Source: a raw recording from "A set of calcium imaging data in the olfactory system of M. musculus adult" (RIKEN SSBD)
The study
Two-photon GCaMP imaging in living mice at several levels of the olfactory system, comparing activity during nasal airflow (natural breathing, artificial sniffing or continuous flow) and during odors at several dilutions.

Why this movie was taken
It is one trial of a concentration series in a tracheotomized mouse under artificial sniffing (one cycle per 0.6 s, inferred). Other trials use a blank, octylamine or other Pna dilutions. Here the label reads 'Pna8100', probably phenethylamine 1:8100, the weakest of the Pna dilutions listed. GCaMP3 reports calcium in mitral/tufted cells of the olfactory bulb (dendrites in glomeruli, inferred). Both panels show the same 509 x 24 µm strip, 0.66 µm per pixel. Top: fluorescence in gray. Bottom: dF/F against the mean of 48-53 s (black no change; red, yellow, white increases; blue, cyan decreases), blurred by 4 µm. Each of 207 frames averages 3 scans, 0.106 s apart, covering 48.0-69.8 s of a 73 s recording. Odor time was not recorded; onset near 55 s is inferred from sampled trials of the series. No motion or bleaching correction; detector offset not subtracted. No structures are labelled.

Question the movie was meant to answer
Does fluorescence along the strip change with the sniff cycle or around the presumed odor time, and if so where, when and in which direction?

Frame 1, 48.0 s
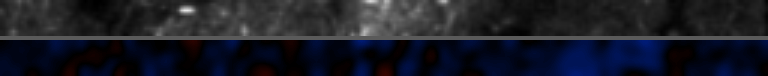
The strip crosses the surface of the olfactory bulb, where mitral and tufted cells send their apical dendrites into glomeruli. There, olfactory sensory axons carrying one receptor type release glutamate onto the dendritic tuft; depolarization and spikes let calcium in, and GCaMP3 brightens. Periglomerular and short-axon cells restrain this drive, so a glomerulus can be excited or suppressed. In other work, sensory neurons also respond to the pressure of airflow, so artificial sniffing can pace the bulb without odor. The trial asks whether a very dilute amine, probably phenethylamine, adds to, shifts or silences that rhythm. GCaMP3 is slow relative to a 0.6 s sniff, so any rhythm should appear as a smoothed ripple.

The bulb is now in its pre-odor state, about 7 s before the presumed onset. Mottled fluorescent neuropil, brightest mid-strip and separated by darker gaps, fits dendritic tufts divided by poorly labelled tissue or vessels, though glomerular borders are not marked. Calcium is near baseline over most of the strip, but a broad, dim stretch beyond the bright middle sits coherently below its own mean. That may be the trough of a sniff-locked cycle in one or two glomeruli; one frame cannot separate this from slow drift or tissue movement.

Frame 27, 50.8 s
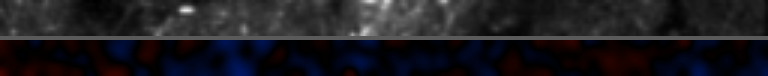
The bulb is still in its pre-odor state, and its mitral and tufted dendrites already follow the artificial sniff. Calcium in the bright middle crests at about 48.2, 48.7, 49.4, 50.0 and 50.5 s, each time some 7-13% above its mean, and falls 7-10% below it in between. Five crests 0.6 s apart match the sniff period. Most other neuropil swings in the same rhythm but less, and the end of the strip nearer the brightest compact structure crests about 0.1 s after the middle.

The shared drive is probably airflow-paced sensory input, which GCaMP3 smooths into a shallow ripple; in other work airflow alone activated the sensory axons of about half of glomeruli (PMC13116878). Movement is a weaker explanation: the strip holds its position, the brightest compact structure does not pulse with the cycle, and cannulating the airway uncouples nasal flow from breathing (shown in rats, PMC3027679). The dip noted earlier beyond the middle was one phase of this rhythm, since that stretch has since risen above its mean several times.

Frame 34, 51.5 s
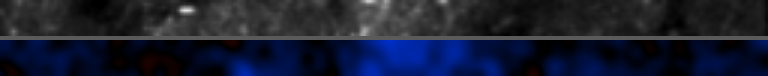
The mitral and tufted dendrites go through one more shared down-up-down swing before the presumed odor onset. Most of the neuropil is below its mean at 50.9-51.0 s, rises slightly above it at 51.2 s, and is mostly below again at 51.5 s. The two troughs are about 0.6 s apart, continuing the sniff-paced rhythm.

The regions do not fall together. The bright middle is back near its mean by 51.3 s and declines to its deepest trough so far, about 14% below the mean, at 51.5 s, while tissue on both sides stays slightly raised until about 51.4 s. Glomeruli may therefore differ in sniff phase, perhaps because their sensory drive or local inhibition differs. The fall takes about 0.3 s, which GCaMP3 can follow: in cortical slices its signal halves in about 0.2 s after a short spike train (PMC3465963). A drop below the mean requires some resting calcium to lose, so the middle is probably active between odors. Its dip need not mean active inhibition.

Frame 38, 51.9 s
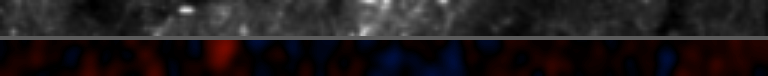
The mitral and tufted dendrites rise out of the shared trough and complete another swing, still before the presumed odor onset. The bright middle is only slightly below its mean at 51.6 s and, with most of the strip, above it at 51.7-51.8 s. That crest follows the 51.2 s one by about 0.5-0.6 s, as expected of airflow-driven sensory input once per sniff. By 51.9 s the middle has slipped slightly below its mean while much of the flanking tissue stays weakly raised, so the middle's earlier decline recurs, as expected if glomeruli differ in sniff phase.

A small patch of neuropil beside the brightest compact structure behaves differently: it starts rising at 51.6 s, reaches about 10% above its mean and remains near that level at 51.9 s while the middle falls. It may be a tuft or cell with stronger or longer calcium entry, perhaps firing spontaneously. Because its neighbours keep the ordinary rhythm, the rise is local rather than a change in the shared drive.

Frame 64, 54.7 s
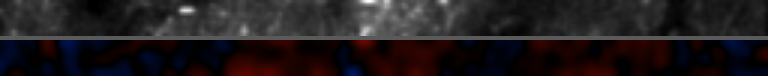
The mitral and tufted dendrites remain in weak pre-odor activity, still paced by the sniff. The middle crests near 52.3, 53.0, 53.6 and 54.1 s and dips to troughs near 52.0, 52.7, 53.3, 53.8 and 54.5 s, each about 8-13% below its mean. The low at 53.3 s is therefore one ordinary trough, needing neither a missed sniff nor suppression, and the bright structure at the middle's edge dims and returns along with the rest of the domain.

The small patch beside the brightest compact structure peaks near 52.3 s, about 15% above its mean, is raised again at 53.5 s, and loses its distinct rise by 54.2 s. A course of roughly 2.5 s, with the sniff ripple riding on it, fits a local calcium event, perhaps spontaneous.

At 54.2 s the dim stretch beyond the middle rises as a block, possibly one glomerulus, slightly after the middle's crest, then falls to baseline by 54.5 s and rises again. This repeats at the sniff period and comes before the presumed onset, so it is not evidence of an odor response.

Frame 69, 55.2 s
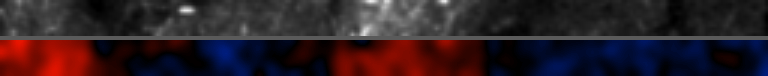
Two separate groups of mitral and tufted dendrites switch on together at 55.2 s, probably the start of an odor response. Just before, the neuropil runs through another shared swing: slightly raised at 54.8 s, then mostly below its mean at 55.0-55.1 s, deepest in the bright middle. Within one 0.1 s step, the bright middle then reverses from about 10% below its mean to 14% above, and the tissue at one end of the strip jumps from baseline to about 20%. Tissue between and beyond them stays at or slightly below its mean.

The middle domain is about 100 µm wide with abrupt edges, matching a typical mouse glomerulus; the end domain is cut off by the strip. Such selectivity, with bright structures holding position, argues against movement. The end domain barely responds in the blank trial, so its drive is probably sensory axons carrying amine-sensitive receptors. The middle also gives a smaller rise at this time in the blank, so part of its response may come from a change in airflow or residual odor when the delivery line switches. A single frame cannot yet show persistence, and the odor time is only inferred. The weak lows elsewhere resemble the preceding trough, so they need not be inhibition.

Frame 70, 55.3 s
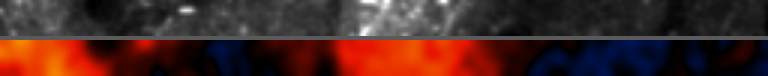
The mitral and tufted dendrites in the two responding domains keep gaining calcium, so the 55.2 s onset was not a one-frame flicker. The end domain remains the stronger. The middle domain climbs steeply, and its far part, which lagged at 55.2 s, has nearly caught up, so the rise now fills the whole roughly 100 µm domain. Its raw fluorescence brightens too, while its bright structures stay in place. This fits one glomerulus whose tufts share the same sensory input and probably excite one another through glutamate and gap junctions; the lag may reflect different dendrites joining slightly later. A climb over successive 0.1 s frames suits GCaMP3 reporting a spike burst, probably during one odor-laden sniff.

Neighbouring tissue stays near baseline, and its lows shrink in most places as the domains rise, so strong lateral inhibition is not apparent. The stretch beyond the middle is the exception: it is still about 4% low at a phase when its pre-odor ripple had usually turned upward. A brief loss of drive or weak inhibition there is possible, but one frame cannot show it. The slight rise bordering the domains may be out-of-focus neuropil or weak recruitment.

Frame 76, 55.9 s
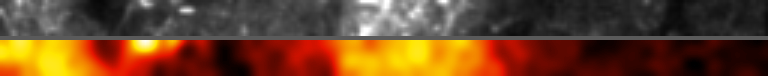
The responding mitral and tufted dendrites now build their calcium sniff by sniff. Both domains crest near 55.4-55.5 s, sag at 55.6-55.7 s without returning to baseline, then climb past the first crest to about 70% above baseline by 55.9 s. This trough follows the one at 55.0-55.1 s by about 0.5-0.6 s, so each sniff probably delivers a fresh volley of sensory input before calcium clears and GCaMP3 decays.

A compact spot between the domains, faintly raised at 55.3 s, joins strongly at 55.4 s. It shows a shallow version of the same sag and second rise, becoming the strongest relative response by 55.9 s, more than doubling its baseline at its core. It may be a dendrite or small cell belonging to a responding glomerulus.

Tissue beyond the middle stays at or below its mean from 55.3 to 55.7 s, so it skips the sniff crest expected near 55.4 s, and rises above baseline only at 55.9 s. Early inhibition from the responding glomeruli could cancel its first volley. The same skipped crest appears in the 1:2700 trial but not clearly at 1:900, so this is tentative.

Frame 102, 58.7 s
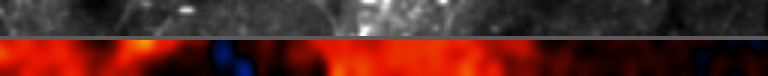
The responding mitral and tufted dendrites have passed from onset into a sustained response still paced by the sniff, and it is now weakening unequally. Both domains stay above baseline throughout, with a crest every 0.6 s: the middle at 55.9, 56.5, 57.1, 57.7 and 58.3 s, the end domain about 0.07 s later.

The end domain loses most, its crests falling from about 70% to 43% above baseline, while the middle's fall only from 70% to 62%. The compact spot peaks later, near 56.6 s, and loses an intermediate share, so it need not belong with the end domain. Receptor adaptation, presynaptic inhibition or falling odor could each contribute.

Tissue beyond the middle is now recruited as well. It rises on every sniff to about 18-22% at the crests and stays above its mean even in the troughs, a sustained gain that the blank trial lacks. It may be a weakly driven glomerulus.

Two small patches between the spot and the middle domain sink several percent below their mean, most steadily after about 57 s. The one nearer the middle also sinks in both stronger phenethylamine trials but brightens in the blank, which favours odor-linked inhibition over a chance focus shift.

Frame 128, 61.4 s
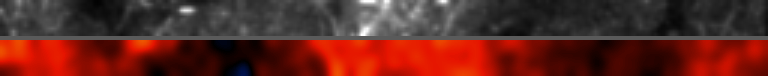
The responding mitral and tufted dendrites are losing sustained calcium, though sniff pacing continues. The end domain's crests shrink from about 40% at 59.0 s to 28% at 61.3 s and the middle's from 58% at 58.9 s to 51% at 60.7 s and 40% at 61.3 s; the troughs sink too, so this is more than a trough. The compact spot declines about as much as the middle. Tissue beyond the middle still rises with each sniff until 60.8 s, then only half as far at 61.3 s. Odor may be clearing, or adaptation and presynaptic inhibition may be reducing each volley.

From 61.2 s the opposite end of the strip, past a dark gap that may be a vessel, jumps from about 6% to 20% above baseline and holds for three frames. The same late rise comes at the same time in both other phenethylamine trials and not in the blank, so it is probably a real response, perhaps release from inhibition as the odor ends, rather than a focus shift.

The two low patches persist through crests and troughs until 61.1 s, then shrink, as fading inhibition would predict, though the sniff upswing also contributes.

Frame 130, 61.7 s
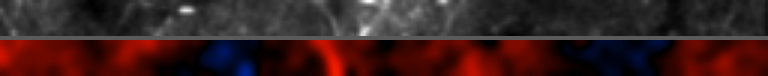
The mitral and tufted dendrites fall away from their last response crest, and the middle domain's response has almost nothing left beneath it. That domain drops from about 31% above baseline to 7% within about 0.2 s. A sniff trough is due now, but earlier response troughs never went below about 25%, so its sustained calcium is draining, probably because odor-driven input has stopped. GCaMP3 decay can account for this speed (half decay about 0.2 s in cortical slices, PMC3465963), so movement is not needed.

The end domain and compact spot weaken but remain raised. The end domain fell later than the middle on each sniff, which may partly explain its higher level. A thin curved process at the middle's near edge also stays raised; it is probably a dendrite that holds calcium longer than the tufts beside it.

The opposite end stays raised, fading from about 20% to 11%, so its late rise continues as a slowly decaying transient. The low patches deepen slightly again and tissue beyond the middle dips to baseline, both fitting the shared trough.

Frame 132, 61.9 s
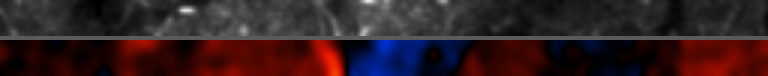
The mitral and tufted dendrites lose most of what remains of the odor response. The end domain fades stepwise to near baseline by 61.9 s, as expected when sensory drive ends and GCaMP3 decays. The bright core of the middle domain goes further: it passes its pre-odor mean at about 61.8 s and is about 11% below it at 61.9 s, already as low as its pre-odor troughs, while its far flank stays weakly raised. It is still falling when the next sniff's upswing should have begun. Losing tonic as well as odor-driven firing would produce this, since a domain that pulsed with airflow before odor has resting calcium to lose.

The neuropil between the compact spot and the middle, including the persistent low patches and a small bright dot, swings the opposite way and is about 12% above its mean at 61.9 s. The same brief rebound appears at this time in both other phenethylamine trials but not in the blank, so release from odor-evoked inhibition is a likelier explanation than a focus shift. The curved process and the opposite end remain raised.

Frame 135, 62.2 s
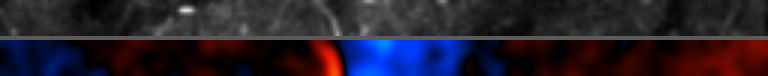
The middle domain's mitral and tufted dendrites now fall well below their pre-odor calcium level and stop following the sniff. The domain sinks steadily from 11% below its mean at 61.9 s to about 24% below at 62.2 s, and the low spreads across its far flank to the domain's edge. The crest due near 61.9-62.0 s does not appear. Tissue beyond the middle does crest, at 62.1 s, so the airflow rhythm evidently continues and the middle has lost its response to it. The end domain also lacks a clear crest and slips only slightly below its mean, to about 5% at 62.2 s.

A smooth fall with no sniff ripple is what GCaMP3 decay looks like once firing stops. Adapted sensory axons, granule or periglomerular inhibition, or afterhyperpolarization could each silence the tufts. A depth shift is less likely, because the slanting process and its neighbours keep their places and dim together with the domain.

The curved process beside it stays strongly raised, so at least one dendrite clears calcium more slowly. The tissue between the two domains only drifts toward baseline, and the opposite end stays raised.

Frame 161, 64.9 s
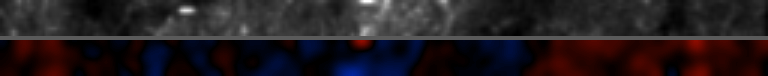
The middle domain's mitral and tufted dendrites reach their lowest calcium at about 62.8 s, some 30% below the pre-odor mean, and then recover one sniff at a time. The crest due near 62.5 s is missing as well as the previous one. The rhythm returns with a small crest at 63.1 s, and later crests climb from about -21% to -14, -11 and -3% at 63.8, 64.4 and 64.9 s, while the troughs between them are still at -29 to -23%. The domain is therefore near its mean only at a crest by 64.9 s.

The end domain does not share this: it is back near baseline by 62.6 s and pulses weakly around it. Pauses this long in the middle fit adapted sensory input or local inhibition; in other bulbs, suppressed mitral/tufted calcium was nearly always matched by reduced glutamate input (PMC8059884), favouring the former. The same long undershoot follows the other phenethylamine trials, a shallower one with the rhythm intact follows the blank, and none follows octylamine. The low extends weakly into the nearest tissue beyond the domain.

The curved process fades to baseline by 63.6-64.0 s, and the slanting process brightens with its domain, as calcium would predict. The opposite end settles to the ordinary ripple.

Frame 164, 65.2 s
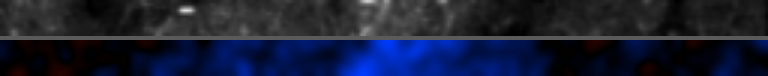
The mitral and tufted dendrites fall together into a trough, and the middle domain returns to a clear low, about 18% below its pre-odor mean. It dips first, slightly at 65.0 s and then steeply to 65.2 s. The end domain is still raised at 65.0 s, as is tissue toward the opposite end, and both approach baseline only by 65.2 s. This order matches the pre-odor swings, when the middle led and went deepest, so the shared sniff rhythm continues, with airflow-driven input waning between sniffs.

The low also spreads through tissue on both sides of the middle, so this trough is not confined to the odor responders. It is nevertheless deeper in the middle than most pre-odor troughs, which were 7-14% below the mean, so part of the post-odor deficit remains beneath the rhythm.

The slanting process and bright compact structures stay in place, arguing against movement, and a 0.3 s fall of this size is within what GCaMP3 decay allows.

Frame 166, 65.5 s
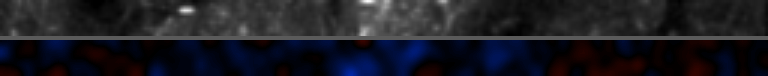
The mitral and tufted dendrites climb out of the shared trough within about 0.3 s, so most of the middle domain's swing since 65.2 s is one phase of the sniff cycle. The middle eases at 65.4 s and is only weakly and patchily low by 65.5 s, about 6% below its mean. The end domain turns weakly low at 65.4 s, after the middle has begun to recover, then returns to a mix around baseline, again fitting different sniff phases. Tissue toward the opposite end reaches its mean at 65.5 s. This recovery comes about 0.6 s after the near-baseline sample at 64.9 s, as expected if airflow again delivers a volley of sensory input.

Both the crest and the trough of the middle still lie several percent below their pre-odor counterparts, so a shrinking post-odor deficit persists under the rhythm. The compact bright structures at the middle's near edge brighten along with the whole domain, as expected if they carry the same calcium signal.

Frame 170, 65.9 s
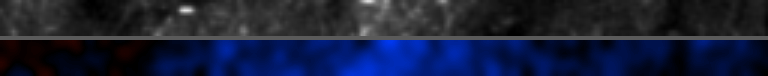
The mitral and tufted dendrites complete another sniff cycle and fall into a trough that spans nearly the whole strip. The middle domain comes closest to its mean at 65.6 s, slips slightly at 65.7 s, then drops steeply to about 17% below by 65.9 s, about 0.6-0.7 s after the 65.2 s trough. The end domain runs later: it rises from 65.6 s, is strongest near 65.7 s, stays raised at 65.8 s and reaches baseline only at 65.9 s. This lag repeats the previous cycle, strengthening the case that the two domains follow airflow-driven input at different phases.

The low includes tissue between the domains and the opposite end, so odor-specific inhibition is an unlikely cause of the swing itself. The middle's crest stays just below its pre-odor mean, however, so a small post-odor deficit or uncorrected bleaching may lie beneath the rhythm. Bleaching cannot explain a 0.2-0.3 s fall, which fits GCaMP3 decay between volleys; a shared movement is unlikely, because it would not make one domain fall after the other.

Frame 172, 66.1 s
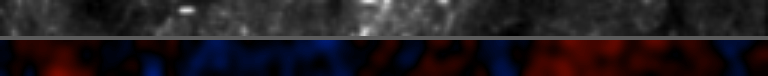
The mitral and tufted dendrites leave the shared trough within about 0.2 s, as expected if the next artificial sniff sends a fresh volley of sensory input. The middle domain's low is already shallower at 66.0 s, and by 66.1 s the domain is a patchwork around its mean with parts slightly raised. The end domain again runs later: it is near or slightly below its mean at 66.0 s, after the middle has begun to recover, then turns raised at 66.1 s.

The middle now briefly reaches its pre-odor mean, but only at a crest; before odor its crests stood 4-13% above it. A deficit of several percent, or bleaching, therefore still underlies the rhythm, though it is shrinking. Tissue beyond the middle rises as a broad block, as it did before odor at 54.2 s, so this is probably airflow-driven activity rather than late odor recruitment. The neuropil between the domains recovers in step with the middle but stays weakly low, so it shares the rhythm from a slightly lower baseline.

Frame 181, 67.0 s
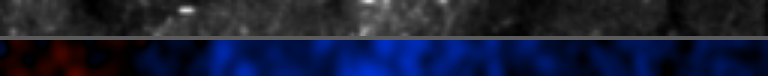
The mitral and tufted dendrites now run through two more sniff cycles, with no sign of a renewed odor response. The middle domain crests slightly above its mean at 66.2 and 66.7 s and falls to lows about 14% below at 66.4 and 67.0 s. With the earlier lows at 65.2 and 65.9 s, that makes four troughs about 0.6 s apart, strong support for pacing by the artificial sniff. The end domain lags again: it stays weakly raised at 66.4 s, reaches its slight low at 66.5-66.6 s and is still raised at 66.8 s as the middle declines, about 0.1 s behind. Its sensory input or local inhibition probably differs in timing.

The neuropil between the domains deepens and recovers with the middle, from a slightly lower baseline than before odor. Tissue beyond the middle rises less in the second cycle.

Bright processes at the middle's near edge dim and brighten together with the whole domain while keeping their places, and regions a short distance apart peak at different times. Both points favour calcium over a cyclic depth movement, without excluding a small one.

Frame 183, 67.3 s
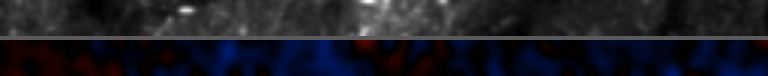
The mitral and tufted dendrites recover from another sniff trough on schedule, with no renewed odor response. The middle domain's deep low at 67.0 s is already shallower at 67.2 s, and by 67.3 s the domain is a patchwork around its mean with parts weakly raised, about 0.6 s after its 66.7 s crest. A fresh airflow-driven volley of sensory input would explain this. The end domain again lags: it slips from raised to a mix around baseline at 67.2 s, while the middle is recovering, then rises weakly across most of its width at 67.3 s.

The neuropil between the domains recovers only partly, supporting a shared rhythm on a slightly lower baseline. Tissue beyond the middle also stays mostly low, without the broad rise seen at 66.1 s, so that rise does not recur with every sniff. Slow drift or bleaching could lower both regions; a similar lower baseline between the domains late in the blank trial shows that it does not require odor.

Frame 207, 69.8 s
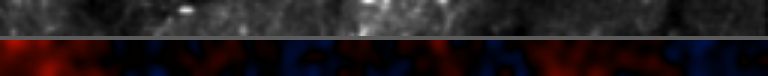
The mitral and tufted dendrites end the movie still swinging with the sniff, without any sustained response like the one after 55.2 s. The middle domain crests slightly above its mean at about 67.4, 67.9, 68.5, 69.2 and 69.7 s and falls some 14-16% below it between, a regular 0.6 s cycle. Its crests and troughs have stopped rising, so averaged over a cycle it settles about 6% below its pre-odor level, perhaps a lasting deficit or bleaching.

The end domain keeps the same rhythm about 0.1 s later, which is why it is still raised at 68.1 and 69.4 s while the middle is already low. Its crests stay near 9-13%, larger than before odor but not growing steadily, so airflow-driven input or spontaneous firing there is stronger than at the start, without a sustained odor drive.

At 69.8 s tissue beyond the middle rises as a block and the neuropil between the domains reaches a mix around its mean, one crest above a baseline that has averaged a few percent low. Domains that peak at different times disfavor uniform depth movement, though tilted tissue remains possible.

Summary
Mitral and tufted dendrites take sensory-axon input in glomeruli, where depolarization and spikes admit calcium and GCaMP3 brightens. From the start, the strip swings around baseline every 0.6 s, most in a bright middle domain (about 10% either way), probably because airflow paces sensory input. At 55.2 s the roughly 100 µm middle domain and one end of the strip switch on together, and a compact spot between them joins by 55.4 s. Both domains reach about 70% by 55.9 s, rise and fall with each sniff, and decline unequally: by 61 s the end domain has lost more than half its response, the middle and spot about a third. Tissue beyond the middle joins from 55.9 s with smaller sniff-locked rises. All responses collapse from about 61.4 s, while the opposite end gives a brief rise. The middle then skips two sniff crests, sinks to 30% below its pre-odor level at 62.8 s, and recovers sniff by sniff until about 66.5 s, leaving a deficit of about 6%. Adaptation, presynaptic inhibition or odor clearance could explain the decline.

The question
Yes for both kinds of change; the cause is less certain. Fluorescence follows the sniff cycle throughout, with a period of 0.60 s before, during and after the response, largest in the middle, and seen in the blank trial too. Movement is a poor explanation: lateral shifts at this period are well below 1 µm, domains peak at different times, and nasal flow in a tracheotomized animal should not share the rhythm of breathing. Around the presumed odor time, the end domain and spot rise strongly here but barely in the blank, so these are probably odor responses. The middle rises in the blank as well, at less than half the size, so part of its response may reflect switching airflow or residual odor. A decrease follows in the middle after 61.8 s. The response is no weaker than in the 1:900 trial, so this label gives no simple dose order. Neither sniff nor odor times were recorded.

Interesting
1. The end domain lags the middle by about 0.1 s, before and after odor and also in the blank. Glomeruli may have different sniff phases, set by airflow arrival, receptor sensitivity or inhibition. Confident of the lag, less of its cause; record sniff pressure and vary the sniff rate.

2. After the response the middle loses its sniff rhythm for two cycles while tissue beyond it keeps pulsing. Its fall is a smooth decay of about 0.4 s, as if firing simply stopped. The same occurs after both other phenethylamine trials, less after the blank, not after octylamine. Adapted sensory axons or local inhibition could do this. Moderate confidence; image glutamate release on the same tufts, and block GABA locally.

3. As the odor response ends, the opposite end rises at 61.2-61.4 s and small patches that sank during the response rebound at 61.9 s, as they do in the other phenethylamine trials. These may be offset responses from release of lateral inhibition. Moderate confidence in the events, low in the cause; vary odor duration and see whether they follow its end.

